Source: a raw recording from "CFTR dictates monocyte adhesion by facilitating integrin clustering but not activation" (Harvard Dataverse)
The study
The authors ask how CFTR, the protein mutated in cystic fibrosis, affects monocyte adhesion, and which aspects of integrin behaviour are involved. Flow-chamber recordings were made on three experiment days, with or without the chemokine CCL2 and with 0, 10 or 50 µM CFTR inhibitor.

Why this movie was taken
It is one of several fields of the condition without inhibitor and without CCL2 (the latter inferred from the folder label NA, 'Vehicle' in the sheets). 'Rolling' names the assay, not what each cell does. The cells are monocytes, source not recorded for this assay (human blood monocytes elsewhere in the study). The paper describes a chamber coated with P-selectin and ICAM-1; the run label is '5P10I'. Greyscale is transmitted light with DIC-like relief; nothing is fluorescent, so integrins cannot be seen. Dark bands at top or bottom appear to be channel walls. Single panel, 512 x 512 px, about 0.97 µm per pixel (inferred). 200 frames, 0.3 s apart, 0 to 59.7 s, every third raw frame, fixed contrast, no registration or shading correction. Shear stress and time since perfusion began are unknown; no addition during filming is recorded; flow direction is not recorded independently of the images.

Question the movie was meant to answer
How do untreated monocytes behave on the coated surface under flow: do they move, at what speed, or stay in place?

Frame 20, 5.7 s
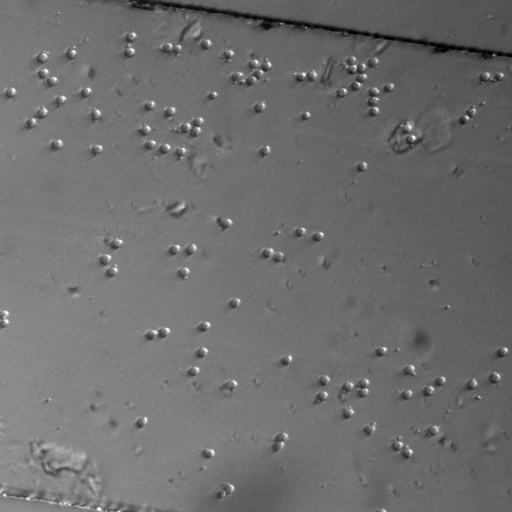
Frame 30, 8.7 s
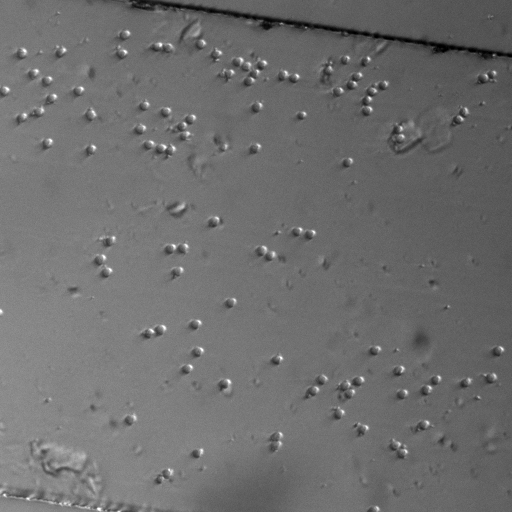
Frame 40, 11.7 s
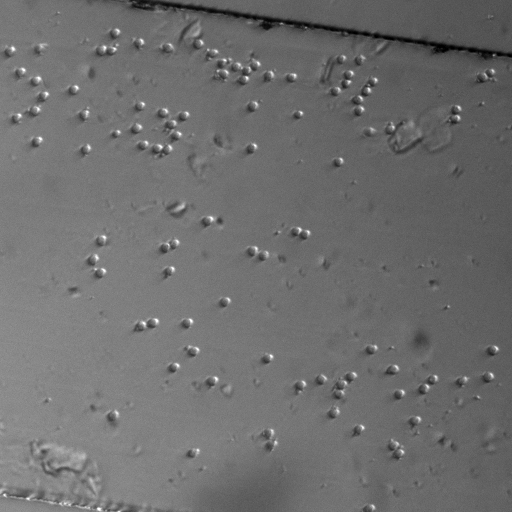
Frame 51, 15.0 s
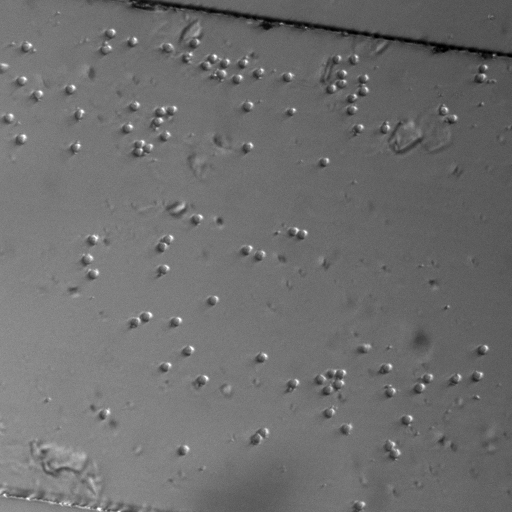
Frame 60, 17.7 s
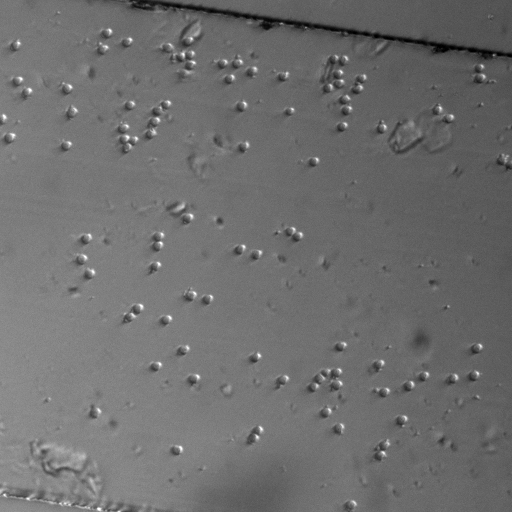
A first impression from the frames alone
Attached particles stay on the side pole of rolling monocytes, suggesting a fixed rolling axis. Seen: in the sampled close-ups from about 5 to 37 s, one monocyte advances roughly 80 µm with a small particle on the flank facing the upper wall, not alternating between front and rear. A second cell looks similar at about 24-32 s, and a mid-left cell keeps a particle on the opposite flank. Inference: 80 µm is more than two circumferences of a 10 µm cell, so a particle on the rolling belt should have passed underneath several times. A particle at the end of the rolling axis would stay put. If so, these monocytes roll like wheels and reuse the same band of microvilli, while particles survive best at the side poles. This could help explain why fast and slow rollers stay so. Gliding without turning is the main alternative, but the lower cell at 0-1.8 s does appear to turn.

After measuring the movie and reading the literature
Rolling monocytes turn like wheels about a lasting axis
A speck on the side of a rolling monocyte stays there for more than two turns because the cell rolls like a wheel; many such cells show the same face, and tend to slow at the same points, each turn, as was already known for a leukaemia cell line.

A monocyte caught on P-selectin is dragged by flow and can slide or turn. The first reader saw a particle stay on one flank of a moving cell and argued that the cell rolls about a fixed axis with the particle near its end. Every-frame tracking supports this for that cell. The nub stays on the wall-facing flank for about 80 um. It is not still, though: it rocks a few pixels forward and back. The raw rocking period, 40 px, is longer than one circumference; it falls to 30.5 px when sudden jumps are capped, a post hoc step. This is the small circle expected near an axis end and speaks against gliding. Of the two other cells named, the mid-left one fits and the second upper one does not fully: its nub swings to the leading edge and back.

The broader evidence needs no nub. A cell's central texture returns after about 31 px of its own travel, one circumference given that touching cells are 10-11 px apart. It does so by sign in 418 of 486 tracks over six movies, and in 185 of 486 above the 95% level of background windows of the same size; 301 do not pass. Mismatched cells show nothing. So many of these monocytes, not all, roll like wheels for at least a turn.

If the same belt touches down each turn, slow points should recur. Dwell time does repeat once per turn on average in all six movies. It survives an independent position estimate and is absent from surrogates carrying the measured along-flow wobble; 186 of 709 tracks exceed their own surrogate level, where about 35 are expected. An unevenly adhesive belt is the natural inference; receptors and microvilli were not seen.

Two parts of the reader's idea fail or stay untested. Better survival at side poles is not established: long-lived nubs number 22 at the front, 21 on the two flanks and none at the rear. In projection a pole particle is always outside the outline, which alone favours poles, and relief shading inflates front counts. A link to lasting speed differences was not shown. Frame thinning is unlikely to create the turn period, since cells move about 0.6 um per frame except in jumps; averaging hides the non-recurring tracks, hence the counts.

The record and abstract report none of this; the paper could not be opened. The result is known in kind: Li, Ha and Chemla (PMC5349612) showed in HL-60 cells that rolling reuses one circumference and dwell repeats each turn. What remains new is the cell type, the P-selectin/ICAM-1 surface, and detection from ordinary translation tracking.

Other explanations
1. Gliding without turning: about 0.03 for track 98. Against: nub rocking and body recurrence. For: a few cells hold a particle at the leading edge for tens of px, so pushed debris or sliding is possible in those.
2. Different particles mistaken for one: about 0.07. Motion is continuous except in fast jumps (about frames 64-68, 127-129), where identity is inferred.
3. Recurrence made by background or the tracking template: about 0.02. Same-mask background prominence is -0.025 to 0.006 against 0.12-0.19 in cells; cross-cell is flat.
4. Dwell repeat made by centroid wobble of a lumpy cell: about 0.06. An independent centroid keeps the effect and surrogates with measured along-flow wobble do not make it. Both estimators use the same images, and the measured wobble does itself recur weakly (0.10 at 31 px), so a small contribution remains.
5. Side-pole bias as better particle survival: about 0.13. Visibility alone favours poles, and front nubs are as common as both flanks together (22 against 21).
6. The nub steers its bulky end to the pole: about 0.15, untested.

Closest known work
PMC5349612 (Li, Ha & Chemla 2017, Sci Rep; opened), the nearest. SAME: leukocyte-like cells on P-selectin roll repeatedly on one contact circumference, v = r*omega with traction; detachments break the relation; dwell repeats every turn (N=30 cells); footprints repeat at pi*d (51 of 63 tracks periodic), read as patchy adhesion. It suggests the rolling plane may shift in non-periodic cells. DIFFERENT: HL-60 line, dark-field granules, P-selectin only; its translation-only control found no periodicity. LEFT AS NEW: the same in monocytes on P-selectin/ICAM-1, dwell periodicity seen from translation alone in many tracks, and a side-pole particle circling the axis in one cell.
PMC4928115 (not opened; search text): neutrophil tethers, slings and microjumps; relevant to the fast jumps.
PMC8230032 (not opened): review of neutrophil tethers.

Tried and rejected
A first nub finder locked onto the leading halo and was discarded; the replacement was checked frame by frame. An all-angle kymograph was dominated by neighbours and background. Side-pole excess was sought with relief-mirrored sectors and not established. A first background comparison used a larger mask for background than for the body; it was redone with equal masks. Using the whole cell disc rather than the body, only 25 of 57 main-movie cells pass. A dwell script crashed on short tracks and was rerun. Searches on platelets carried by rolling leukocytes and on rolling axis found nothing closer.

